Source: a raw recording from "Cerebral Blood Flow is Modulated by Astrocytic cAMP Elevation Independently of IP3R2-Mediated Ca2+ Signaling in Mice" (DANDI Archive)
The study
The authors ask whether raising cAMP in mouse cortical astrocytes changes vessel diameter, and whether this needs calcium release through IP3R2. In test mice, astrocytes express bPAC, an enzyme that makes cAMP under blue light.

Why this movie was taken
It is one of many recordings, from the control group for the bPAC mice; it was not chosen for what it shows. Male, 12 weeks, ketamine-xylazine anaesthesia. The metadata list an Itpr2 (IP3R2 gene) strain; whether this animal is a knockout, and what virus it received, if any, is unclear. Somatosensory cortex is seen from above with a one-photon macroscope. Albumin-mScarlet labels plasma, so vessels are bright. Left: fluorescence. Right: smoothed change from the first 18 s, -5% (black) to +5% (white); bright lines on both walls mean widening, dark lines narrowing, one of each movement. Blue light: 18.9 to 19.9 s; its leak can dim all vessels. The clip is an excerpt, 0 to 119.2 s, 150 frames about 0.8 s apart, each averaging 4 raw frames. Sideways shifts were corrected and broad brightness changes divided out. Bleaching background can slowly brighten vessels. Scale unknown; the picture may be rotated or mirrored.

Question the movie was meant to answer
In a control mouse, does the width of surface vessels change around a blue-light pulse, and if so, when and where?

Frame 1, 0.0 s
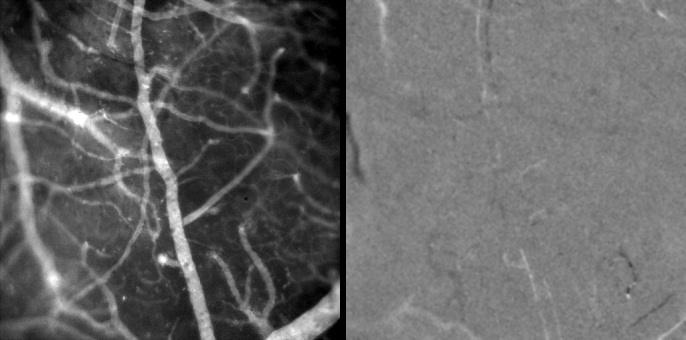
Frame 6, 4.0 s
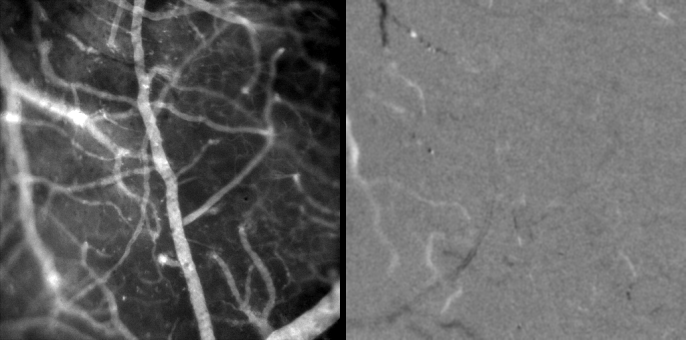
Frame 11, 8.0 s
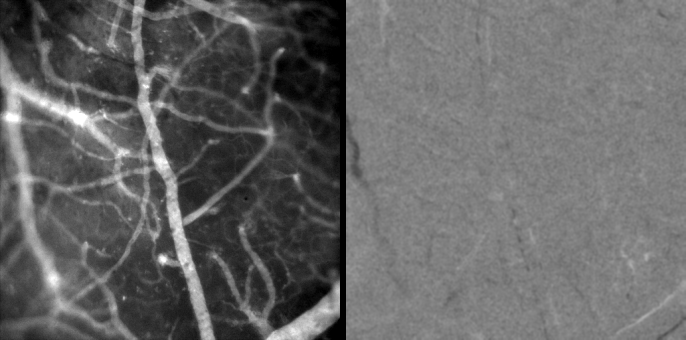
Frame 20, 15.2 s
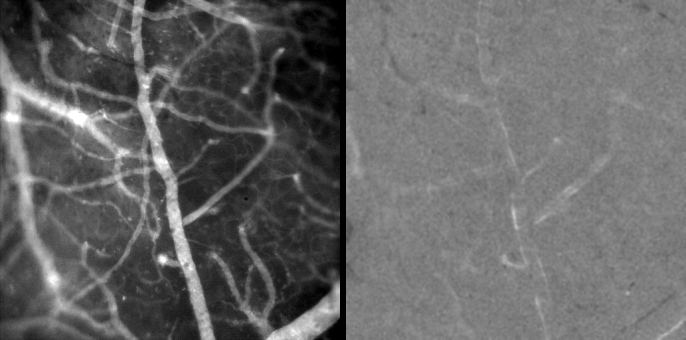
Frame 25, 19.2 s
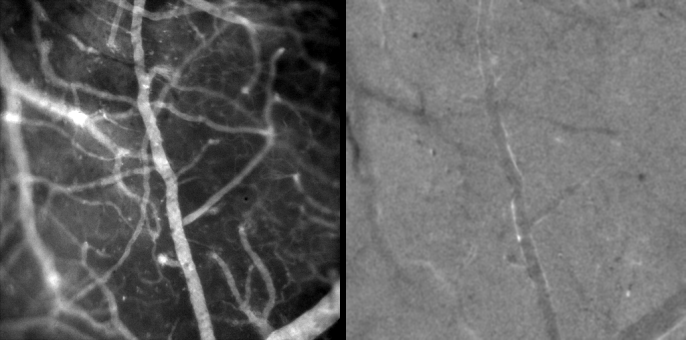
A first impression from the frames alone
Plasma content in two separate vessels seems to change reciprocally: side vessel plasma-rich when the thin vessel is plasma-poor. Frames: the side vessel is bright while the top of the thin vessel is dark at 4.0, 20.8, 23.2, 36.8, 44.0, 47.2, 71.2, 95.2, 104.8 and 108.8 s. The opposite occurs at 0.0 s. The notes describe each vessel alone, not this pairing. Known: red cells and plasma can divide unequally at branches. Inference: a common upstream or downstream event, such as alternating inflow or a breathing-related pressure wave, may shift red cells and plasma in both vessels in opposite directions. The frames viewed are a selection, and tilt or aliasing could couple them. Tilt alone poorly explains the thin vessel being dark above and bright just below in one frame.

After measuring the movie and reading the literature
Two brain-surface vessels brighten in opposite turns
In one recording of one anaesthetised mouse, labelled plasma in two separate brain-surface vessels brightens and dims in near mirror image, and the pattern moves along each vessel with a short delay, as if carried by the blood; what links the two vessels is not visible.

What is missing comes first. There is no red-cell channel, flow speed, respiration trace or raw-rate movie, and whatever joins the two vessels lies outside the picture. The cause is untested, and the count is one vessel pair in one of six movies.

Labelled plasma is bright and red cells are dark, so a lumen should brighten when it carries more plasma. The first reader saw two vessels take turns, and they do: opposite in 121 of 150 frames and in 63 of the 65 frames with large excursions, r = -0.79 at zero lag, beyond every circular shift and 5,000 surrogates, in every third of the movie, and from before the light pulse.

The place needs correcting. The wide side vein does not change; a narrower vessel or stream on its left flank does. The top vessel changes only above a junction at (40,48).

Movement is the obvious suspect. Fitted on the other half of the picture it explains 53-89% of wall signals, about 16% of these signals, and leaves r = -0.79. A fit that includes these vessels absorbs three quarters of them, but still leaves -0.69. The top vessel does look wider when dim (r -0.89), opposite to dilation; its centre loses light with no gain beside it, opposite to blur. Normalisation leaves a faint surround, too weak to account for the side vessel. Frame averaging could fold breathing or heartbeat into the shared 0.375 Hz line, but without that line r is -0.78.

The signal also travels: 0.22 s over about 50 pixels of the side vessel and later still below, 0.24 s up the top vessel, in both panels and without the rhythmic line; other vessels showed no such order. Below 0.2 Hz the order is less tidy, and in one thin branch it is reversed with poor correlation. A pressure wave would be effectively instantaneous. I infer changes in blood composition carried by flow (about 75%), and only weakly a common unseen node dealing plasma-rich blood alternately (about 35%). One rhythm swinging two unrelated streams is as likely.

No clear second case appeared in five other movies. The record does not mention it; the paper could not be found. The nearest paper opened, PMC9270315, predicts haematocrit oscillations in model networks. What is left as new is a mirror-image pair of surface vessels in vivo, seen once. Raw frames, a wider field, respiration and labelled red cells would decide.

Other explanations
1. One rhythm (breathing, heart, pressure) swings two independent streams or mixing points in opposite directions, no shared node: about 35%. For: shared 0.375 Hz apparent line, possibly an alias. Against: r -0.78 without it and -0.91 below 0.06 Hz; slow common drives remain possible.
2. Movement, local tilt or focus: about 5-8%. For: whole-frame fit absorbs 75-77% (but contains the vessels); the top vessel is apparently wider when dim, as in defocus. Against: right-half fit leaves -0.79; dim phases lose light at the centre with no gain in the flanks; ordered delays.
3. Width or thickness changes: about 10%. For: depth is not seen. Against: half-maximum width falls when the vessel brightens; main vessel width unrelated, r -0.09 and 0.05; transit too slow.
4. Brightness normalisation: under 5%. It makes a surround (background left of the top vessel r -0.72, SD 0.25%), but background between the vessels has SD 0.09% against 0.90% in the side vessel.
5. Blue light: not supported as the cause of the opposition, which starts at frame 1. The means do shift after 20 s (side 0 to +1.3%, top 0 to -1.4%); one movie cannot separate light from drift.

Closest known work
Nearest: PMC9270315 (opened at passages): theory that uneven haematocrit splitting plus a redundant link can give self-sustained oscillations; it cites in vivo red-cell flux fluctuations (Kimura 1996) and earlier models (Kiani 1994). Same: time-varying haematocrit sharing. Left as new: an apparent mirror-image pair of surface vessels in a living mouse cortex, with transit along each, in one movie.
PMC7571285 (opened at passages): microfluidic network; local dilation raises haematocrit near by and lowers it opposite. Differs: imposed and in vitro.
PMC6750893 (opened at passages): mouse cortical capillaries and simulation; haematocrit heterogeneous and fluctuating; phase separation mostly relevant at capillary bifurcations, which also counts against expecting it in large vessels. Differs: time-averaged, no paired surface vessels.
PMC9606131 (opened at passages): the plasma label; red cells are dark stripes in capillaries. Supports contrast only.
PMC10487464 (opened at passages): related work on diameter.
PMC4552763 (abstract only): simulated plasma/cell separation at bifurcations.

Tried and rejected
Against my reading, all reported: 0 of 5 other movies; 29 of 150 frames not opposed; whole-frame nuisance fit absorbs 75-77%; half-maximum edges of the top vessel do move, correcting my earlier 'edge unmoved'; delays below 0.2 Hz are less tidy (y=20 in the top vessel +0.14 s, out of order; lower side path 0.26 and 0.56 s instead of about 0.5 and 0.8 s); delays in the thin branch past the crossing fall with distance (0.40, 0.20, 0.12 s, c about 0.5), so no flow direction is claimed there. Delay control: the same procedure on four other vessels gave no ordered delay except near zero drift; spreads reached 0.2 s but at c of 0.35-0.65, and the best-correlated one (c 0.9) gave 0.04-0.06 s, not ordered. Other vessels as partners: |r| 0.05-0.26. Block search without full motion removal gives strong negative pairs in movie 163, at 0.617 Hz with opposite walls, i.e. movement. One failed script.
Raw-data handling: averaging 4 frames can alias breathing or heartbeat into the 0.375 Hz line but cannot create opposite signs or ordered delays; shift correction and normalisation were tested above; the excerpt (raw frames 231-830 of 1600) limits how long the link is known to last; display clipping affects about 1% of top-mask values.

